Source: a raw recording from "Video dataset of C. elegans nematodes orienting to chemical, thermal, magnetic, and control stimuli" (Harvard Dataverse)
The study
The authors filmed groups of wild-type adult C. elegans on agar in chemical, thermal or magnetic stimuli and in controls, to compare migration strategies using tracked centroids.

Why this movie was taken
It is one of many assays, a control for magnetotaxis in which coils cancel the Earth's magnetic field in the arena. Nominally 20-30 day-1 N2 adults are placed together in a droplet at the centre of a 10 cm agar square; they can crawl away only once it is absorbed, at an unrecorded time. Single greyscale USB-microscope view, no fluorescent marker; worms are small bright curves. Only the central ~36 mm is seen, roughly 56 µm/pixel (inferred). 360 frames, 5 s apart, about 30 min (inferred; no timestamps). Body undulations are not resolved, clumped worms merge, and worms may leave or re-enter the view. Assays were randomly rotated. Background subtraction and dimming leave dark halos around clumps and dim worms that stay put; fixed dark dots, crosses or scratches are taken to be plate features, reflections or pen marks of unknown meaning.

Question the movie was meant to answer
With the magnetic field cancelled, how do the worms move and distribute from the release point over time, and is there any preferred direction?

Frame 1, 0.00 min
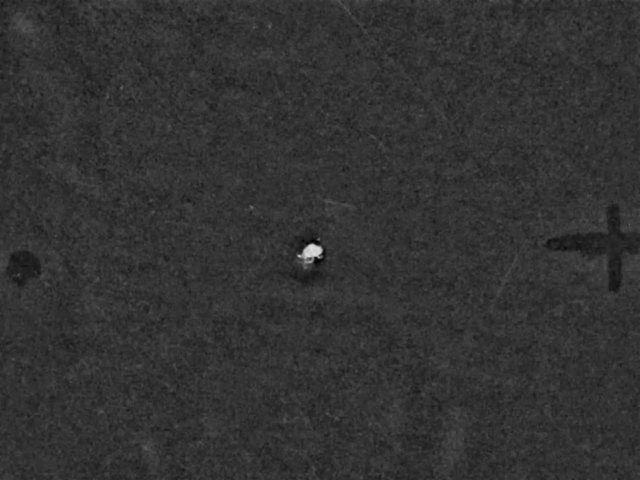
The animals are a group of nominally 20-30 young adult *C. elegans*, each about 1 mm long, that crawl on agar by passing dorsoventral bends along the body. Motor neurons drive waves of body-wall muscle contraction, and a thin water film presses the worm to the gel so that the bends grip and push it forward. In other work, worms taken off food first search locally with many reversals and sharp turns, then over many minutes make longer runs that carry them away. Sensory neurons bias those turns when a gradient exists; AFD neurons have been proposed to sense magnetic fields, though that claim is disputed. With the Earth's field cancelled here, the worms should lack that cue, so the movie tests whether they spread evenly or still lean one way.

At the start the worms are all packed at the release point, in a merged mass little more than one body length across, with no worm visible on the open agar. A few thin curved bodies project from its lower edge, so some worms may be at the margin already. Capillary forces at the droplet's edge probably still hold the group, but one frame cannot show whether the liquid has been absorbed, nor can individuals be counted.

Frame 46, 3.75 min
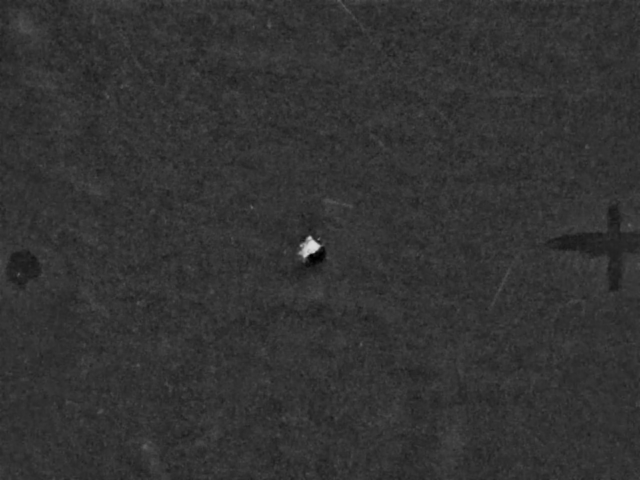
The worms are alive and moving but have not begun to disperse. The mass changes outline from one view to the next: the curved bodies at its lower edge are no longer distinct by about 1.25 min, a small loop shows near 1.83 min, thin bodies poke out below again from about 2.0 to 2.5 min and are drawn back in, and by 3.75 min the mass is angular with short projections. No worm appears on the open agar, so bodies reaching past the margin are repeatedly pulled back or withdrawn rather than starting an exit.

A freely crawling adult typically covers roughly 0.1-0.2 mm per second, enough to go from the centre to the edge of this view in about one and a half to three minutes. The whole group staying put therefore suggests confinement, probably by surface tension of unabsorbed liquid, with worms swimming and pushing against one another inside it. Mutual clinging in a wet tangle could also contribute.

The group has drifted only about 0.3 mm, mostly upward. That is probably rearrangement within the droplet, and the dark patch beside it may be a subtraction ghost, so neither indicates a preferred heading.

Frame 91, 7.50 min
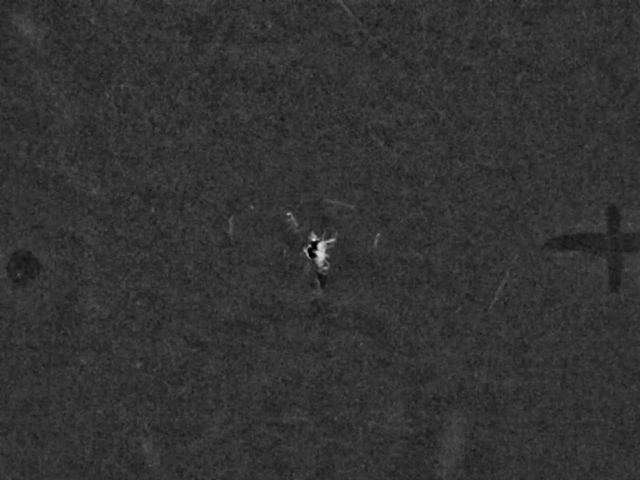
The worms have begun to disperse, and the change is abrupt. The group stays a compact, shape-changing mass through 6.25 min. It then opens into a ragged cluster with bodies reaching outward, and one worm is clear of it on the right by 6.75 min. By 7.50 min a few separate worms lie on open agar, the farthest roughly 5 mm out, while most remain tangled at the release point.

Release of several worms within about a minute, after minutes of none, supports the droplet explanation; in other plate assays worms are likewise freed to crawl by removing the liquid around them (PMC4525075). As agar soaks up the last liquid, its surface probably stops holding the worms in, and the thin film left lets their bends grip. The farthest worm breaks away to the upper left only at about 7.1 min, so it travels at roughly 0.2 mm per second, a brisk crawl, and confinement had not obviously impaired it.

The first leavers lie to the right, upper left and left, with another body extending below. They are too few to test for a preferred direction, and early exits may simply reflect where each worm lay in the tangle.

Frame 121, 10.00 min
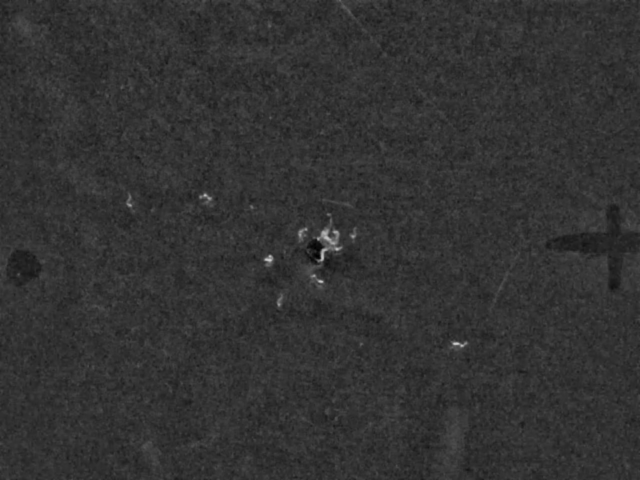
Release has become a gradual unravelling, and the freed worms are behaving very differently from one another. One apparently runs to about 14 mm up and left of the release point by 8.75 min, at up to roughly 0.2 mm per second, then bends back and is about 11 mm out by 10.00 min. Another leaves from the lower right of the tangle and holds a fairly steady course to the lower right, about 0.07 mm per second. Two more circle the tangle instead: one sweeps from its right side round beneath it to the lower left at about 0.1 mm per second, and one loops out on the left and turns back, neither going more than about 4 mm away. The one lingering on the right even drifts back toward the group.

This mixture fits early off-food search, in which interneuron circuits switch worms between forward runs and reversals or turns, though individual reversals are not resolved here. Looping back around the start is what local search would produce.

By 10.00 min about eight worms are separate and the remaining tangle is looser, with individual bodies visible. That others linger suggests droplet release alone does not set departure; residual moisture, contact or local search could hold them. The two farthest worms lie on roughly opposite sides, so no shared heading is evident.

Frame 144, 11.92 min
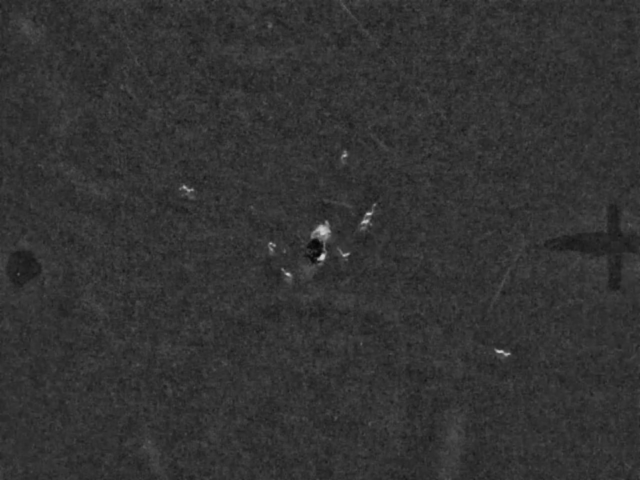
The worms keep leaving one by one, and the freed ones alternate between fast travel and lingering. The farthest worm on the left apparently doubles back on itself at about 0.2 mm per second, then nears the left edge by 11.25 min and is not seen afterwards, so it has probably left the view. The next worm on that side moves less than about 2 mm in the same two minutes. The lower-right worm's steady run breaks: it advances, hovers within a millimetre or so for about a minute, then resumes outward. Such stop-and-go paths fit local search, though reversals, turns and simple pauses cannot be separated here.

From about 11.25 min more worms head off up and right, and one runs upward at roughly 0.13 mm per second. Because the remaining tangle holds together in a compact mass, contact or residual moisture may still be retaining worms. The latest exits favour the upper right, but neighbours leaving one clump are not independent evidence of a preferred heading.

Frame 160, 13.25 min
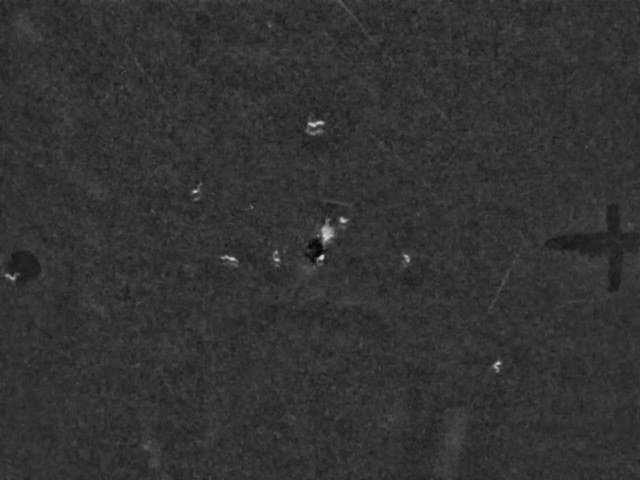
The freed worms are still searching locally: they meet and part, and some turn back instead of pressing outward. Above the release point, one worm runs up at about 0.1 mm per second, then stalls about 7 mm out from 12.33 min. A second curves in at similar speed, and by 13.00 min they overlap. Left of the clump, two worms converge near 12.58 min and separate within 15 seconds, one then running left at 0.1-0.14 mm per second. Touch can trigger reversals in *C. elegans*, but chance crossings would look the same.

A worm re-enters at the left edge at 12.33 min, advances over a millimetre inward, then backs or turns outward. It may be the earlier leaver, so that exit need not have been lasting dispersal. The lower-right worm has stalled, briefly looking compact, probably during a tight turn. The worm right of the clump apparently rejoins it, while one that had headed up and right bends downward and ends about 5 mm to the right. At the old site, one body is left behind as the tangle draws away upward: by about 12.4 min it sits alone there in a hooked shape and does not move, probably a quiescent or injured worm. The earlier upper-right lean has not persisted, and headings remain scattered.

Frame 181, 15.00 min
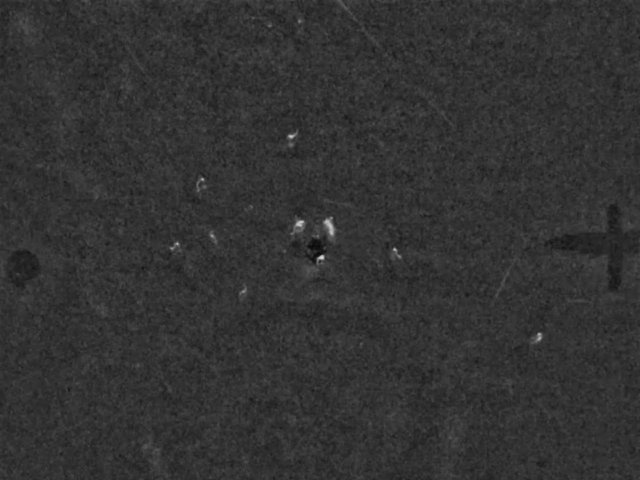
The last tangle now loosens, and the worms it sheds mostly stay near the release point. One worm slips off its top by about 13.5 min, circles left and comes down to rest beside the old site about 1.5 mm away. By 14.17 min the compact mass has stretched into a strand. Bodies form an arc at 14.67 min, and as one worm at the arc's left end comes free and joins the circling worm, two groups lie under 2 mm apart at 15.00 min. Drying may have weakened their adhesion; the arc could follow a residual moist rim or body contact, though neither is visible.

Two worms head off lower left at about 0.08-0.09 mm per second, one from beside the clump and one that emerges across the old site at 13.67 min; they then diverge, one turning up and the other down. The upper pair also parts: one runs upward, while its partner stays and later drifts back. The lower-right worm advances about 3 mm, then stalls from 14.17 min, as does the left runner. Edge crossings continue on the left, though identity is uncertain.

This is still stop-and-go local search. More separate worms lie left than right, but shared exit sites could explain that without a directional cue.

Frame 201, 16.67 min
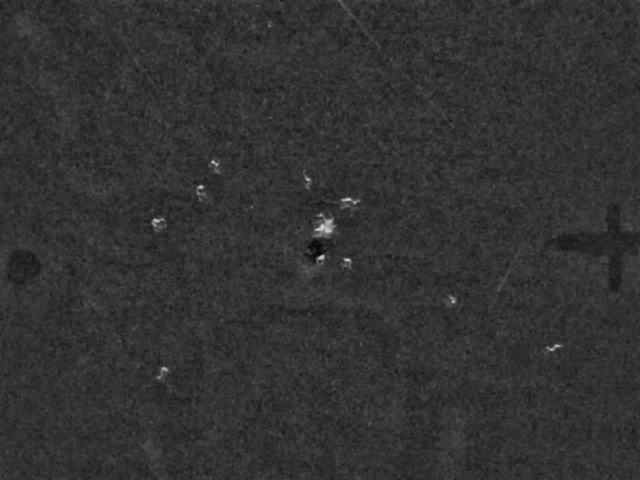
The tangle's split does not last: of the two worms beside it, one is back against the knot by about 15.2 min, while the other creeps up past it and is above it by 15.75 min, so the knot persists as one loose, shifting mass. N2 worms carry an *npr-1* variant known to suppress social clumping (PMC3937155), so capillary attraction between wet bodies or residual moisture is likelier than social attraction, though neither is visible.

Dispersal stays uneven. One worm leaves the tangle toward the lower right at roughly 0.1-0.15 mm per second, then stalls by 16.42 min about 8 mm out. The lower-left runner keeps going, ending about 6.5 mm farther on, while another left-hand worm barely moves throughout. Return is also common: the right-hand worm drifts back to about 2 mm from the tangle, and the upper worm comes down about 2.5 mm and meets the worm that had crept past the knot. Reversals and turns thus still cancel much of the outward progress, as in local search. Simultaneous outward and inward paths on several sides show no shared heading.

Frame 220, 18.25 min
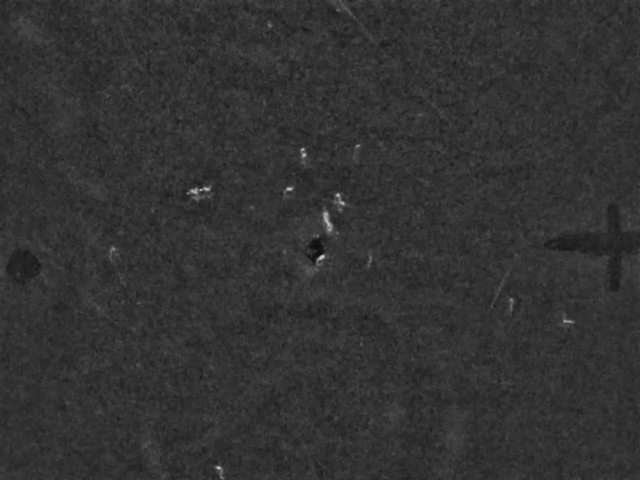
The knot at the release point is now shedding its worms upward, and only a thin strand about one body length long remains, probably a few worms lying side by side. One worm leaves toward the upper left by 16.92 min and moves slowly. The worm just above the knot first draws back against it, then from 17.75 min bodies separate there again and one runs up at about 0.08-0.09 mm per second. As the pile thins, contact and capillary attraction probably hold less well, though neither is visible. The hooked body beside the old site stays in place; its outline narrows slightly near 17.4 min, just as a neighbour passes within a fraction of a millimetre. It therefore looks like a real, nearly quiescent worm that was nudged or shifted its posture.

Freed worms still search with pauses and turns. The lower-left runner goes about 1.5 mm farther down, pauses from about 17.1 to 17.50 min, then reaches the lower edge at roughly 0.1 mm per second. Both lower-right worms turn: one curves up, right and slightly back, while the other advances about 3 mm, then swings upward. Two upper-left worms meet. Worms now occupy several sides, and the latest upward exits share one source, so they are weak evidence for a heading.

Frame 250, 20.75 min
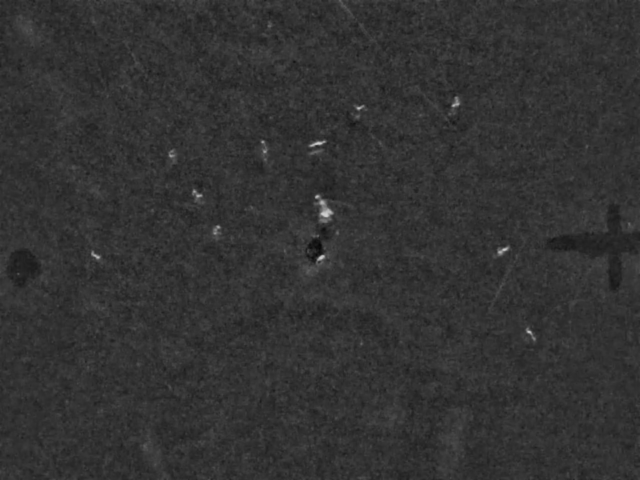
Shedding from the knot has paused: the worm just above it is back in contact by 18.67 min, and no clear new leaver follows. The remaining few worms bend, arch and bunch while shifting slightly upward, so they are active and probably held by contact or residual moisture. The hooked body beside the old site has not moved, as expected of a quiescent or injured worm rather than one held by its neighbours.

Freed worms still alternate runs and stalls. The worm that had lingered right of the knot now travels about 10 mm up and right, at up to 0.11 mm per second, showing that dwelling can give way to a long run. Both lower-right worms move up or inward, then stall from about 19.5 min. The upper-left pair separates while another worm arrives nearby after a leftward run of about 7 mm. The lower-edge worm disappears, probably leaving view; one apparently enters above.

Most separate worms now lie above the release point, but shared upward exits and off-view losses could produce that lean without a directional cue.

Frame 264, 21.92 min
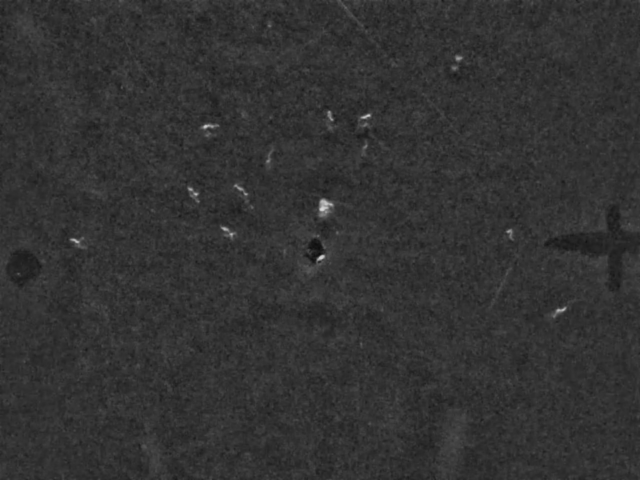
The worms still held in the knot are being released again: two leave almost together on different sides. The worm arching from its top swings left and comes free by 21.34 min, while another projects from the right side and is clear by about 21.50 min. Each then crawls at roughly 0.1 mm per second, one left and the other up and right, ending 4-5 mm from the knot. The few left behind draw into a compact clump about one body length across. One departure may have loosened the contact or wet film holding the second worm.

Freed worms keep changing course. The upper-left worm drifts left, then runs back up and right at about 0.1 mm per second. Both right-hand worms dip before turning upward, and the farthest upper-right worm climbs 2-3 mm, then stalls. Such turns suit continuing local search, though omega turns and reversals cannot be told apart. Three worms share a late up-right heading, but others go left or linger, so this brief overlap is not evidence of a common cue.

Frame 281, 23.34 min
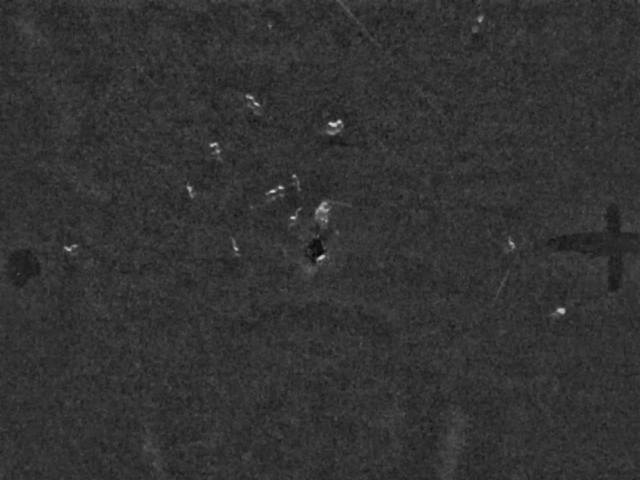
The knot is shedding worms again while freed worms turn back toward it, so release and return now overlap. It stays compact until 22.42 min, then stretches left within 15 seconds; two bodies project from its left side by 22.75 min, and both lie just left of it by 23.09 min. Meanwhile a worm from above descends at roughly 0.1 mm per second and touches the knot's edge only at about 22.9 min, after those two had begun to emerge, so its arrival did not set them off. The recent left-hand leaver probably reverses or turns, coming back to meet one of them by 23.34 min. The remaining knot looks thinner, though subtraction dims stationary worms.

Encounters have mixed outcomes: a pair to the left parts within about 15 seconds, while two worms above stay together for about a minute, perhaps held by their wet surfaces. The far upper-right worm runs at about 0.1 mm per second, nears the upper edge, then hovers and turns slightly back; the right-hand worms linger. Worms still lie mostly above and left, but these returns argue against a sustained shared heading.

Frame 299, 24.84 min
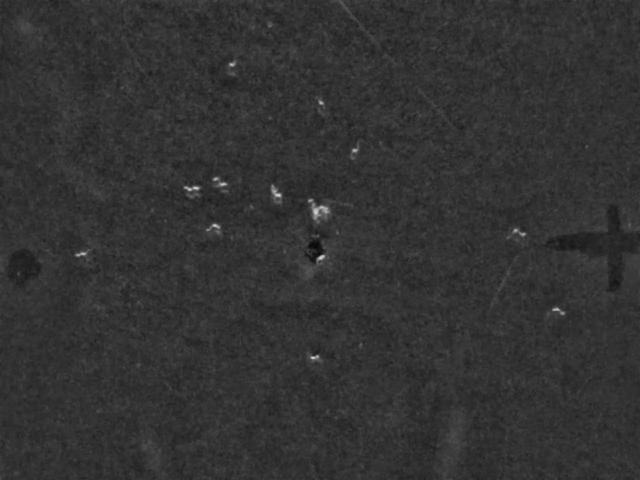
One worm beside the knot now makes the first sustained downward run for several minutes. It is the uppermost of the three bodies lying just left of the knot: it slides down past the knot's left edge by 23.84 min, runs on at up to about 0.2 mm per second, slows from 24.34 min while bending right, and ends about 8 mm below the knot, some 6 mm below the release point. The other two bodies converge and overlap, and at least one worm stays there. The knot itself spreads and projects a body without a clear exit.

Above, the touching pair separates by 24.34 min, one worm heading up and left, the other right and down, so the contact, possibly capillary, was temporary. The far upper-right worm apparently leaves over the top by 23.84 min. The far-left worm comes inward nearly 2 mm, then reverses or turns outward, while an upper-left worm descends toward a lingering neighbour. These opposed paths still resemble local search, and the downward run further weakens the case for a shared upward heading.

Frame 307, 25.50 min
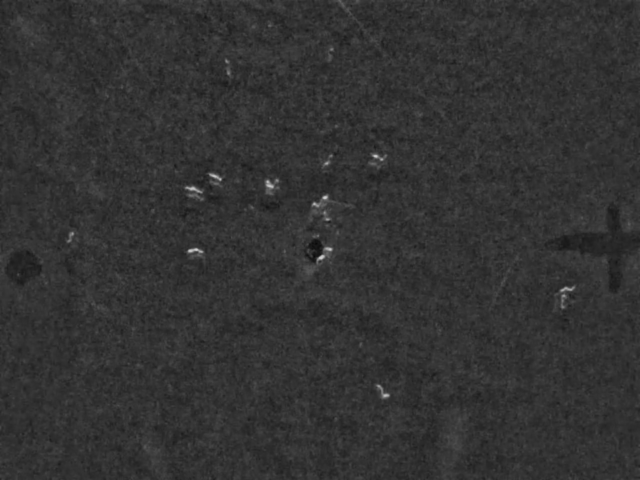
The knot now unravels in more than one direction. It is still compact at 24.92 min, then splits into strands by 25.09 min. One worm stretches upward and by 25.42 min is clear, reaching about 2.5 mm above. A second body, probably also from the knot, appears beside the immobile hooked body at the old release site by 25.50 min. The few left behind lie loosely spread, as expected if contact or residual moisture is holding them less firmly, though either could re-form a tangle, as before.

Freed worms keep mixing runs with turns. The downward runner does not stall but holds a lower-right course for over 4 mm at about 0.1 mm per second. The worm up and right of the knot descends until 25.09 min, then reverses or turns and heads up and right. At the far right, one worm travels about 4 mm down to meet a nearly stationary neighbour. Several left-hand worms linger. Simultaneous runs up, down and outward again show no shared heading.

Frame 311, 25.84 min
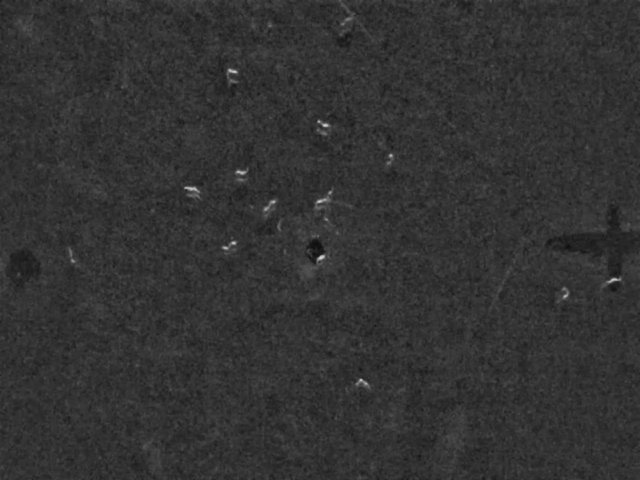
The worm that had appeared beside the immobile hooked one proves fully mobile: it crosses the old release site within 5 seconds, then curves up and left, covering about 3 mm at roughly 0.15 mm per second. The hooked body still does not move. The knot is now a thin strand with one end reaching up and right and a faint body just below it, probably two or three worms, and the worm that left it earlier continues upward at about 0.1 mm per second.

The downward runner ends its run: it looks compact at 25.67 min, then heads left and slightly up, consistent with a sharp turn, though a reversal cannot be excluded. At the far right, the touching pair separates, one worm moving nearly 3 mm right while the other stays. Two left-hand worms now crawl right, toward the middle, and a bunched neighbour straightens and moves down. Another worm climbs near the top. Inward and outward travel coexist, as in continuing local search without a shared heading.

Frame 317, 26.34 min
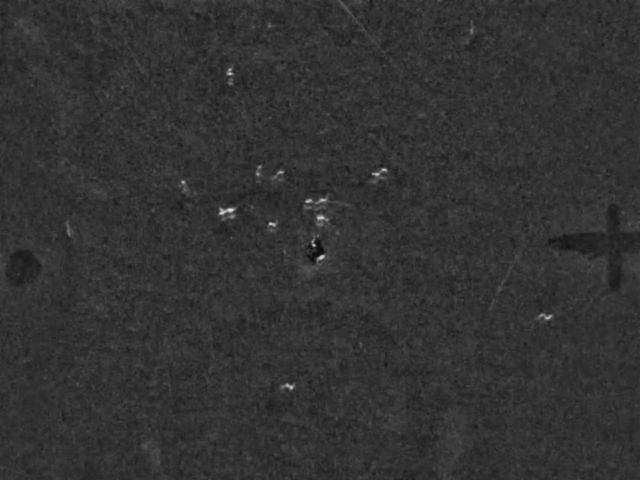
The knot opens by another route: its worms separate in place instead of running off. From 26.17 min the strand loosens into bodies lying above and below one another, and by 26.34 min at least three lie apart within about 1-2 mm. The worm that had crossed the old release site does not clearly rejoin them. It curves up and right at roughly 0.15 mm per second, then apparently dips past the knot's lower left, to just above the old site by 26.09 min and onto it by 26.34 min. Since it passes about a millimetre or more from the strand, the worms more likely loosened through their own movements or a failing wet adhesion than through its contact.

The knot's upward leaver turns or reverses, coming down and left nearly 4 mm at about 0.12 mm per second. Two left-hand worms meet near 26.00 min, then apparently pass, although a touch-evoked reversal would look the same. The lower runner sustains its new leftward course for about 4 mm. One worm leaves at the right, another leaves over the top, and one enters there. No shared heading emerges.

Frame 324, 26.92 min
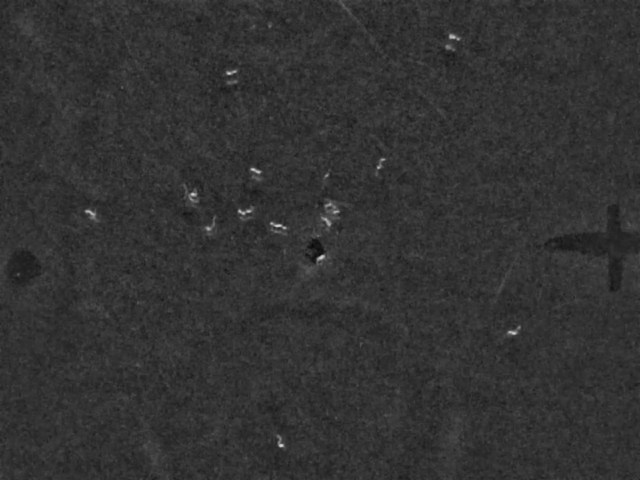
The separation at the knot reverses within seconds: its worms come back into contact, cross over one another and largely stay. The body at the old release site rejoins by 26.42 min, making a compact mass at 26.50 min that soon spreads into crossing bodies. One worm slips out upward by 26.92 min, about 2 mm clear. The worms are evidently strong enough to part, so firm trapping looks less likely now; weak wet adhesion plus local turning would explain the regrouping.

Contact also remains brief elsewhere. To the left, an overlapping pair parts by 26.50 min; one worm moves off at roughly 0.1 mm per second and touches another neighbour by 26.92 min. A second pair meets near 26.42 min, then one stays while the other heads down and left.

The lower runner turns sharply downward after 26.42 min, covers over 2 mm in 15 seconds, then slows. The far-left and lower-right worms both crawl inward, from opposite sides, as undirected search would produce.

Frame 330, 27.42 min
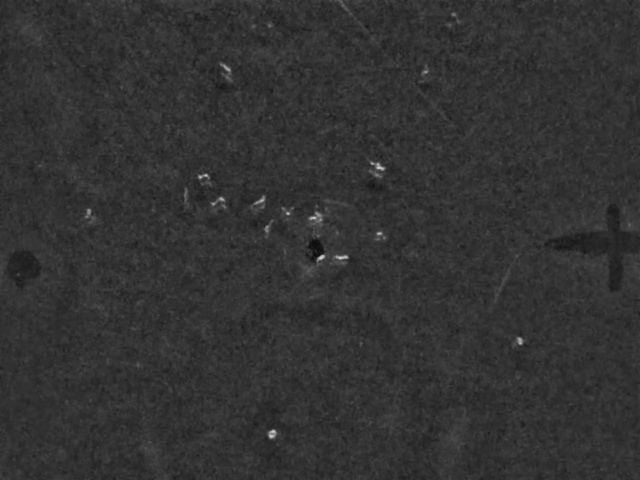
The knot is losing worms again, now from its right side. Two bodies separate there by 27.17 min; one crawls right at about 0.12 mm per second, while the other descends about 1.5-2 mm and turns in beside the still immobile hooked body. The few worms left at the knot stay bunched, so departure still seems to depend on the individual worm or its local contacts.

Recruitment by chance encounter continues alongside. The earlier upward leaver bends right at about 0.09 mm per second and overlaps the upper-right worm by 27.42 min. A left-hand worm descends toward the knot at similar speed, ending less than 2 mm away, while an overlapping pair farther left parts.

Course changes are frequent: the far-left worm's inward run reverses or turns back outward, and the lower runner stalls curled into a small ring, suggesting a deep omega-like bend. The top-right worm travels about 2 mm down and left, and another appears behind it, probably entering over the top. Opposed headings persist.

